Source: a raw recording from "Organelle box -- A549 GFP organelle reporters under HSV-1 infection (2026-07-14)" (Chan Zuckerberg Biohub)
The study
Live A549 human lung adenocarcinoma cells, one GFP-tagged organelle marker per well, are left uninfected or infected with mCherry-tagged herpes simplex virus 1 (HSV-1) at MOI 3 and imaged on a spinning-disk confocal every 3 h.

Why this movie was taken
It is one of 32 infected fields with this marker (wells C2, D2), alongside 18 uninfected fields (A2, B2), collected to compare organelle patterns with and without virus; nobody chose it for its content. This is well D2. Top left: GFP, labelled EDC4 (P-bodies), but the name is doubtful: the pattern matches ATG101 (autophagosome formation sites) on other plates, so two lines may have been swapped. Top right: label-free phase. Bottom left: viral mCherry, which fills infected cells. Bottom right: Hoechst (DNA). Six frames at 0, 3, 6, 9, 12 and 15 h after virus addition; 0.351 µm per pixel. GFP is a maximum projection that may miss part of the cells' depth; the other panels are single planes. Fluorescence has gamma 0.7, fixed contrast and possible saturation; bleaching, drift and focus are uncorrected. Cells can move, divide or detach unseen between frames.

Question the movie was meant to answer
Do the GFP pattern, cell shape, nuclei and viral mCherry signal change over 15 h after virus addition, and if so, when and in which cells?

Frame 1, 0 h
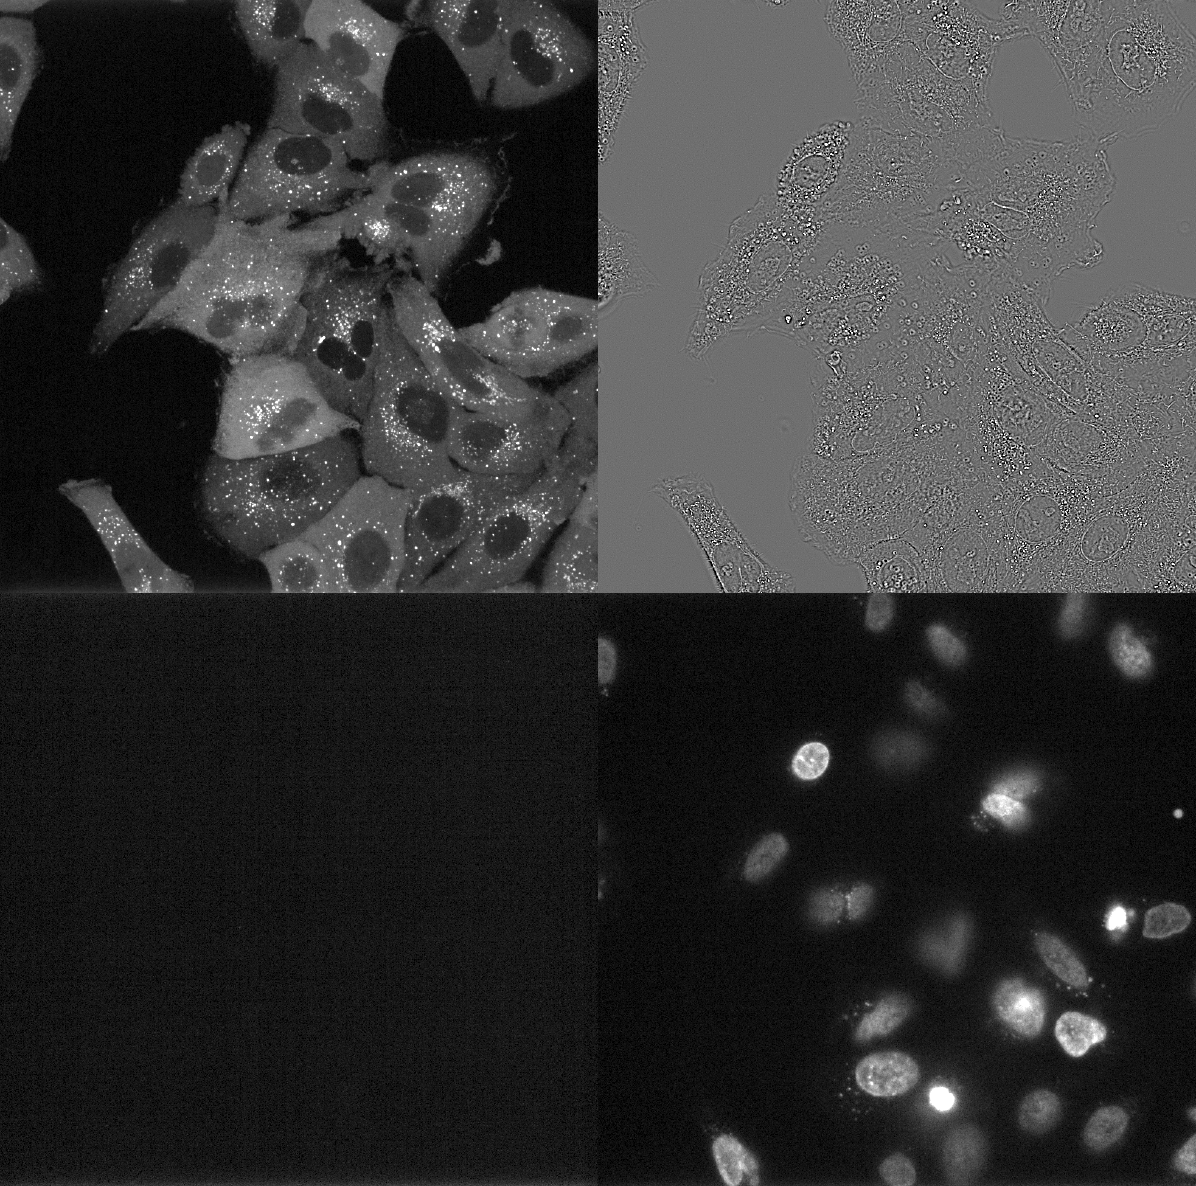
These A549 cells are flat epithelial cells that will serve as hosts for HSV-1, and at 0 h they show no visible sign of infection. In other work, HSV-1 enters by membrane fusion, its capsids travel along microtubules to the nucleus, and viral DNA is transcribed and replicated there while viral proteins shut down host mRNA and blunt autophagy. Viral mCherry is still absent, as expected before viral genes have been expressed, so this frame is each cell's own baseline.

The cells are spread and joined in an island with open edges, and phase shows granular cytoplasm around intact nuclei. The GFP-tagged protein is partly soluble in the cytosol, largely excluded from nuclei, and concentrated in dozens of puncta per cell, often crowded beside the nucleus. If the tag is EDC4, these are P-bodies, where mRNA is decapped and stored; if ATG101, they are sites where the ULK1 complex starts autophagosomes. The number and perinuclear crowding perhaps favour ATG101, but do not settle it. Expression varies between neighbours, so each cell is best compared with itself.

Most nuclei are oval with interphase chromatin, many slightly out of focus. At least three cells have two or more nuclei or a deeply lobed one: two neighbours in the middle of the island and one at its upper right edge. Multinucleate cells here therefore need not be products of viral fusion. A few compact, intensely Hoechst-stained bodies are probably dying cells or debris, present before any viral effect.

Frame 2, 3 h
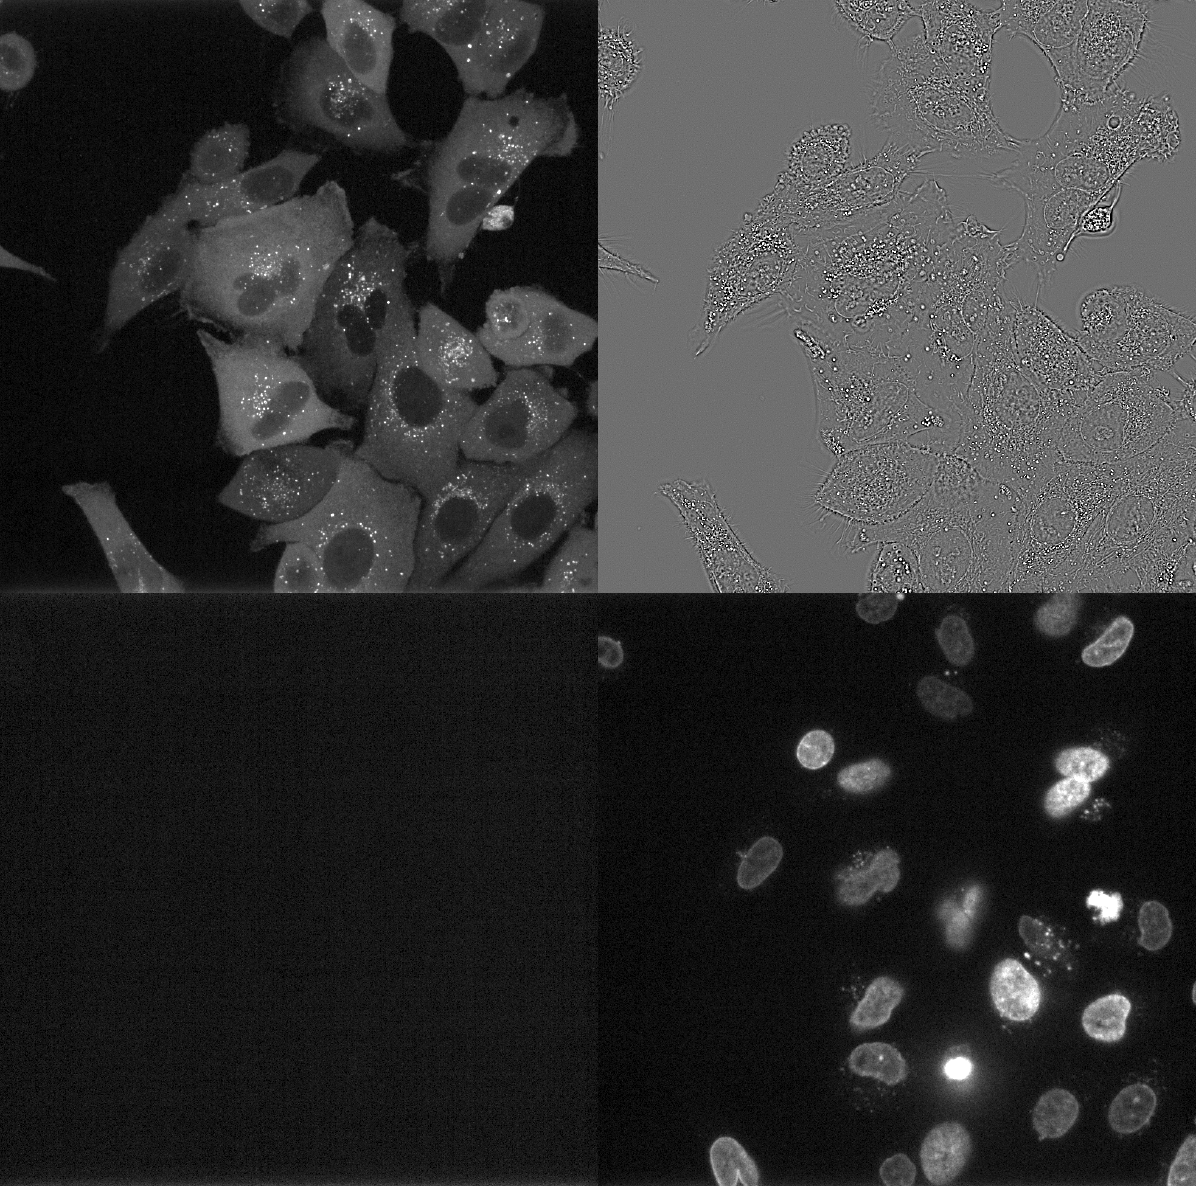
The cells have loosened their contacts and begun to retract, and viral mCherry is still at background, so no cell shows reporter expression yet. At MOI 3, capsids may already have reached many nuclei and begun immediate-early transcription, but that would be invisible here. The upper-right binucleate cell has moved about 20 µm away from its neighbours, opening a gap in the island; fine fibres fringe several edges, and one cell at the left margin has rounded. The area covered by cells falls by about 12%, whereas it grows by 5 to 12% over the same interval in two uninfected fields of this experiment. An effect of the virus or its inoculum is therefore likelier than ordinary A549 motility, although different handling of the wells is not excluded.

The GFP-tagged protein still gathers beside nuclei, but puncta look fewer or dimmer in several cells, most clearly in the isolated elongated one. One of the two uninfected fields dims as much, so this does not point to viral disassembly of the structures. Nuclei keep interphase chromatin. Several, including that of the left-edge spread cell, have thin Hoechst rims, more often than in uninfected fields; very early margination is possible, but better focus contributes and two nuclei had rims at 0 h. In Vero cells, chromatin still lay both at the periphery and in the interior at 4 h (PMC6832731). The clumped, intensely Hoechst-stained DNA at right lies with a rounded body against a living cell, probably a dying cell, predating infection.

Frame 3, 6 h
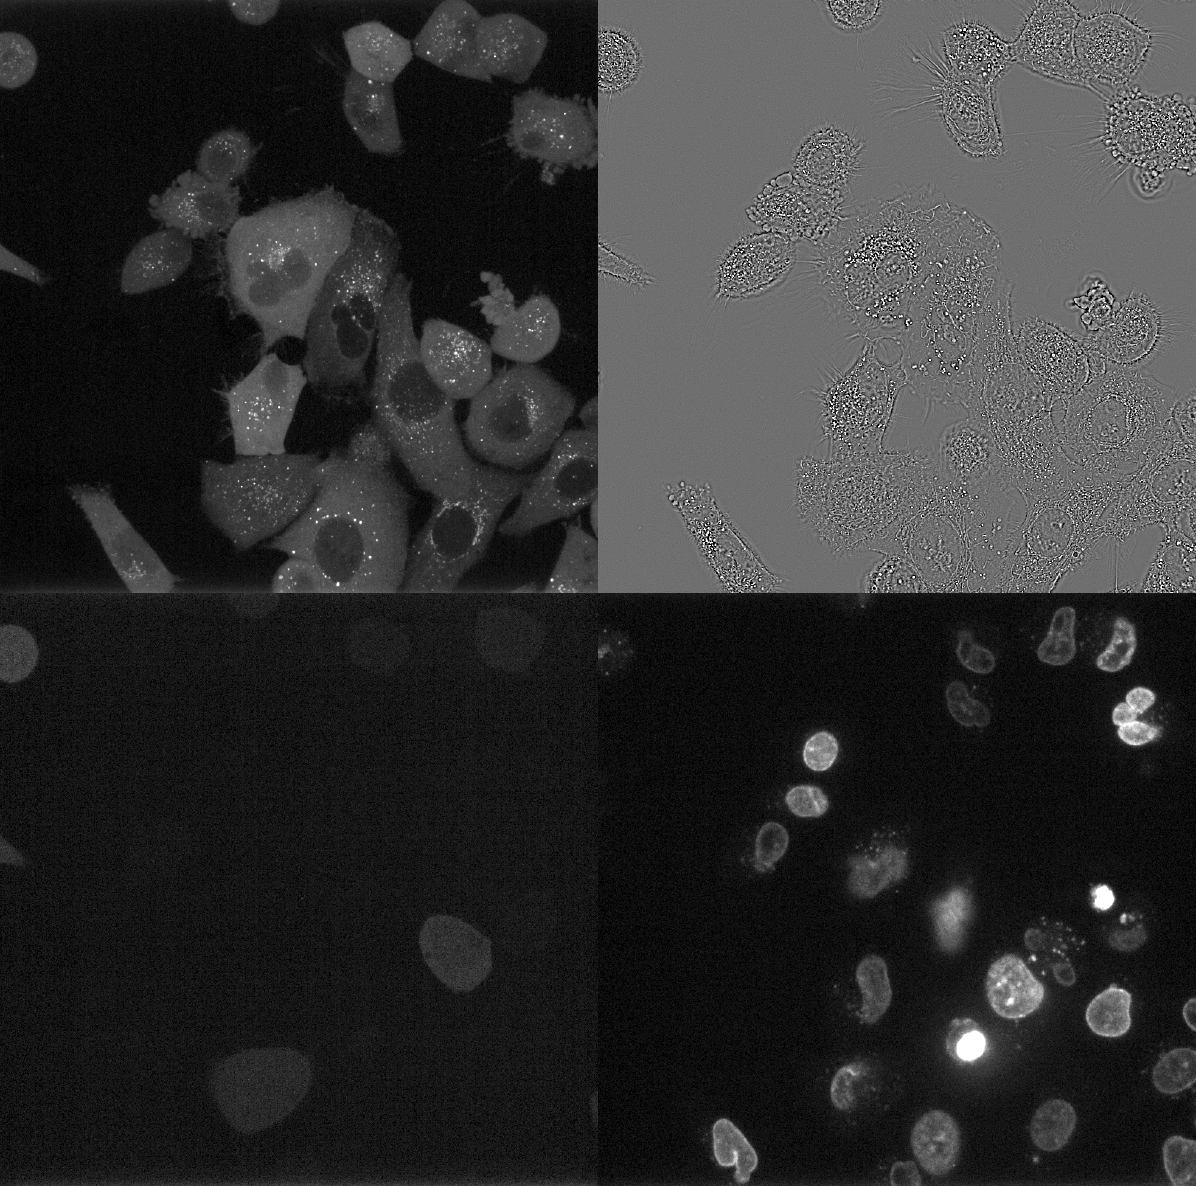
HSV-1 has now reached reporter expression in a subset of cells. Viral mCherry is brightest in the left-margin cell that had rounded by 3 h, so that rounding was probably an early viral effect. It also fills the compact, puncta-rich cell at centre right, the spread cell near the bottom of the island and a sliver at the left edge, with faint signal in some top cells. This staggering probably reflects how many genomes each nucleus received and when they were transcribed.

Retraction is wider than reporter expression: many cells have contracted, leaving fine retraction fibres, and the multinucleate cell has balled up and blebs. Cells now cover about a third less area than at 0 h, while the uninfected fields have kept spreading by 10 to 18%. Loss of adhesion caused by infection is therefore likely in cells that show no reporter yet, although no marker here tells which of them carry virus.

Several nuclei are bent, lobed or clearer inside with Hoechst at the rim. Growing replication compartments could push chromatin outward, but contraction and focus also matter. The centre-right expresser's nucleus already appears only as small pieces among Hoechst-stained dots.

GFP puncta persist in mCherry-positive cells, especially the centre-right one, so early viral gene expression does not dissolve these structures.

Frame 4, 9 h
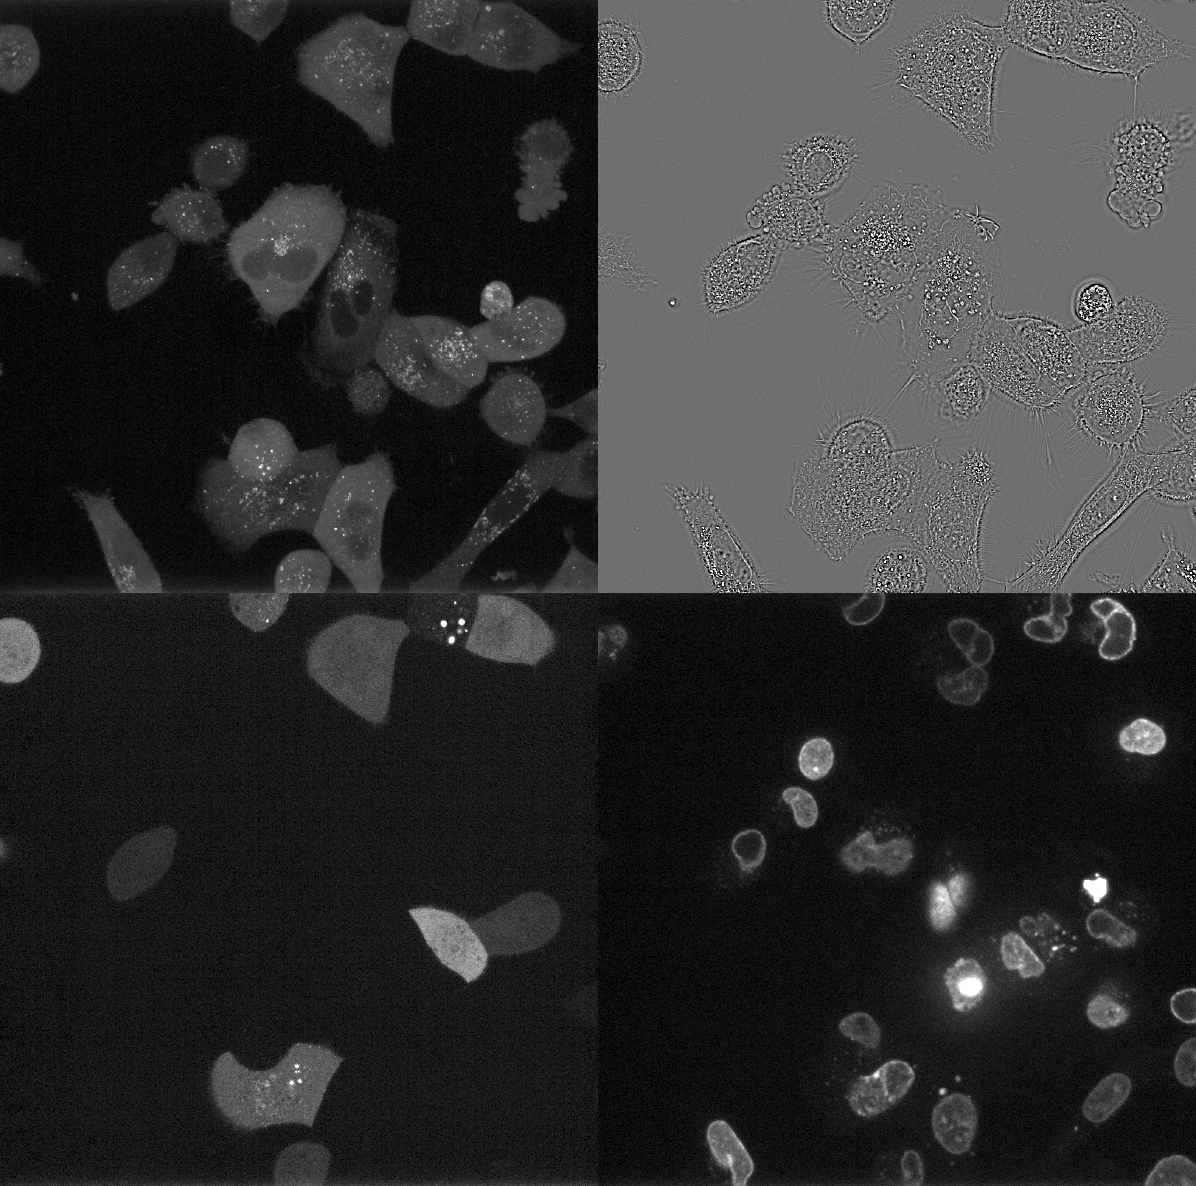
HSV-1 gene expression is accelerating: viral mCherry has risen strongly in cells that already expressed it and has become clear in others, including the oval cell left of the central binucleate cell. That cell's nucleus has gone from a rim around weakly stained chromatin to a thin, nearly empty shell, and the top-right nucleus has hollow compartments divided by a septum. This coupling strengthens the 6 h idea that replication compartments are pushing host chromatin outward. A few mCherry-poor cells also have rimmed nuclei, so reporter level is an imperfect stage marker.

Two joined top cells have probably fused. At 6 h a sharp border separated them, the upper had about twice the GFP of the lower, and only the upper showed mCherry. Now no border remains, GFP is nearly level, mCherry is even throughout, and two nuclei touch inside one outline, as expected if their cytoplasms had mixed. Viral glycoproteins on the infected cell's surface are the likely cause, though the merger itself fell between frames.

Bright mCherry foci in two cells may be aggregates or lysosomal protein. Several mCherry-negative cells have contracted, while the blebbing multinucleate cell has shrunk, still without mCherry, leaving a viral cause uncertain. GFP puncta persist in strongly expressing cells, so infection has not simply dissolved these structures.

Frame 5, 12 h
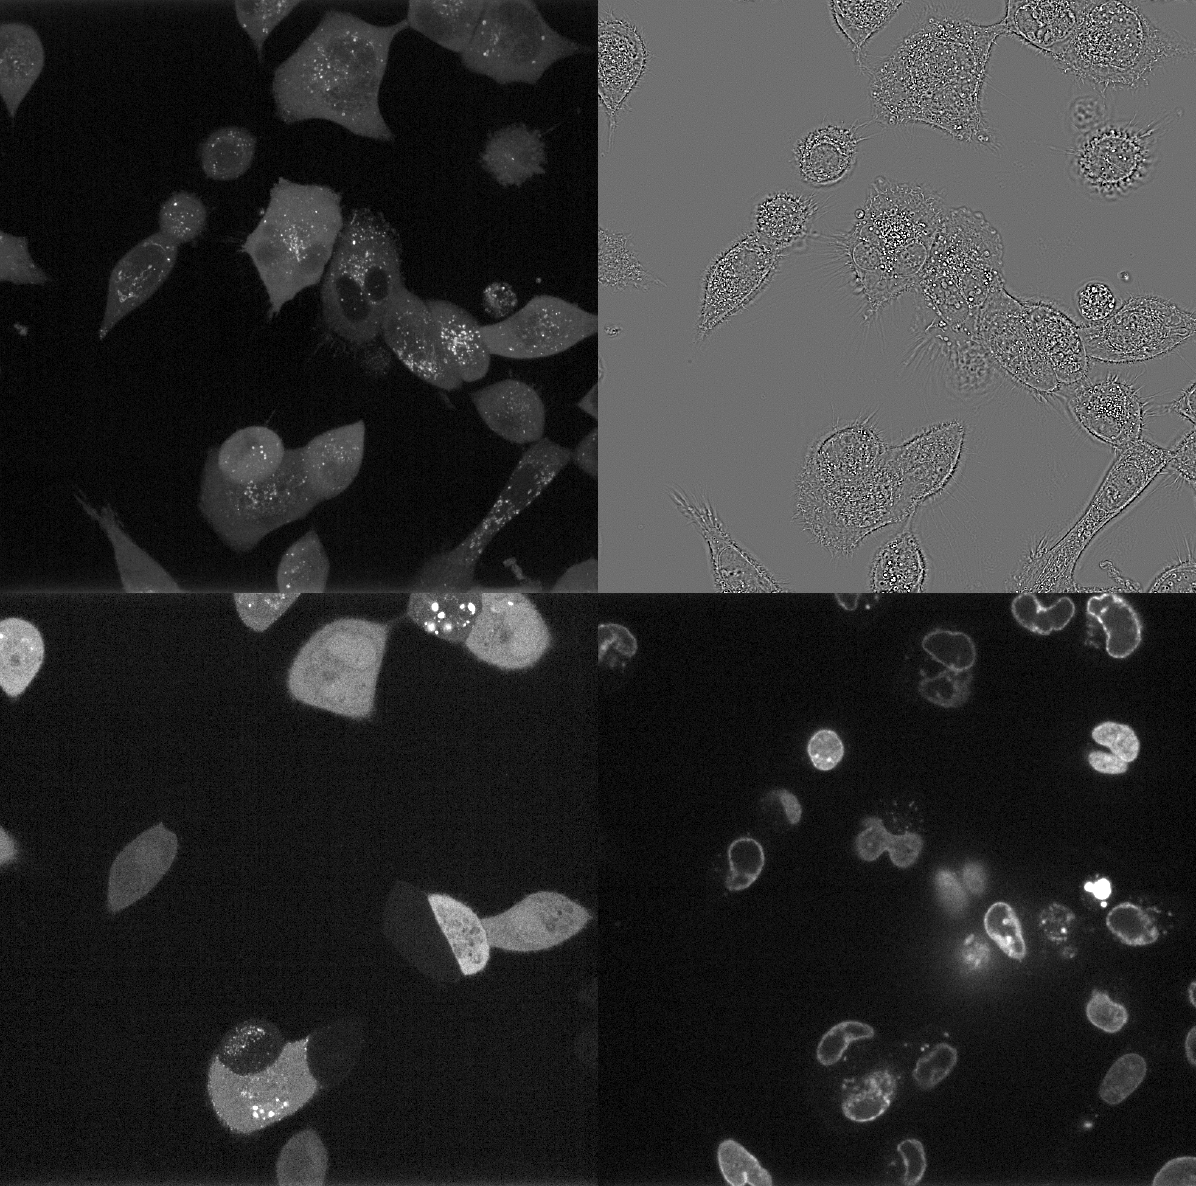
HSV-1 gene expression is now detectable in more cells that touch strong expressers. Viral mCherry has risen sharply in the large top cell and in the right-hand partner of the bright centre-right cell, while faint new signal fills that bright cell's left neighbour and two cells beside the lower spread cell. Spread across contacts is possible by 12 h, but nothing here shows virus passing between cells, and delayed expression from the original inoculum fits at least as well. In other cells, nuclear capsids were absent at 4 h and present at 8 h (PMC6832731), which leaves little time for a second round to reach reporter expression.

Chromatin follows the same pattern: all three newly positive cells now have rimmed nuclei, which at 9 h were mostly filled, and the left oval cell's shell has gained a septum. Replication compartments are therefore probably already large when reporter is barely detectable. The large top cell still holds two distinct nuclei in evenly filled cytoplasm, supporting fusion. The two central binucleate cells keep filled nuclei and no mCherry.

Bright mCherry foci have multiplied in the foci-rich top cell and appeared in the upper cell of the lower cluster, favouring progressive aggregation or lysosomal accumulation. GFP puncta persist, regathered beside the nucleus in the lower spread cell. The formerly blebbing multinucleate cell is now rounded and spiky, still mCherry-negative, so its blebbing was not simply terminal.

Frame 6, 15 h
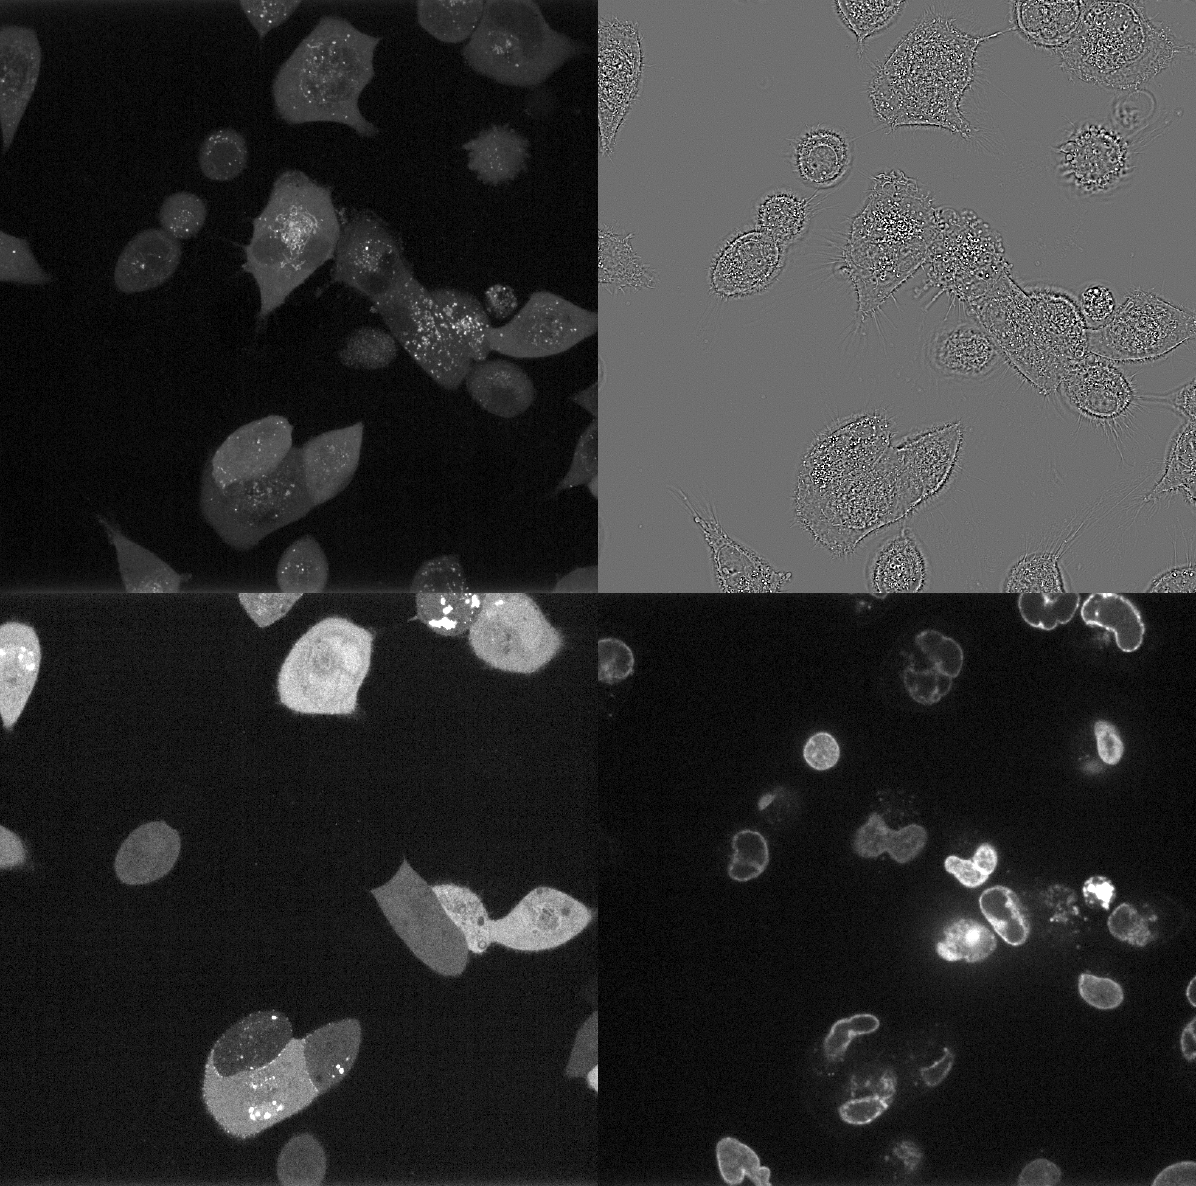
HSV-1-infected cells are moving into later expression at different times, and most neighbours remain separate. The bright centre-right cell's left neighbour and the right-hand cell of the lower cluster have gone from barely detectable to clear viral mCherry, and a right-edge cell now carries clear signal. Sharp steps in diffuse mCherry persist at these contacts, so freely diffusing reporter is not equalising and these neighbours have probably not fused. The even mCherry of the large top cell is the contrasting case. Bright foci have appeared in the lower right-hand cell and dots line the cluster's contacts, perhaps aggregates or internalised material.

Chromatin disruption advances: the large top cell's two touching nuclei are now divided into several compartments, and the bottom-edge expresser's nucleus has gone from a clean rim at 12 h to a faint, ragged patch. The left oval cell has rounded around its septate nucleus. Faint Hoechst fragments remain in the vacuolated centre-right expresser, whose nucleus was already in pieces at 6 h.

GFP puncta are more numerous in the centre-right cell's left neighbour as mCherry rises. The left central binucleate cell, still mCherry-negative with filled nuclei, also crowds its puncta, so this redistribution is not specific to reporter expression. Its right-hand binucleate neighbour has contracted, also without mCherry.

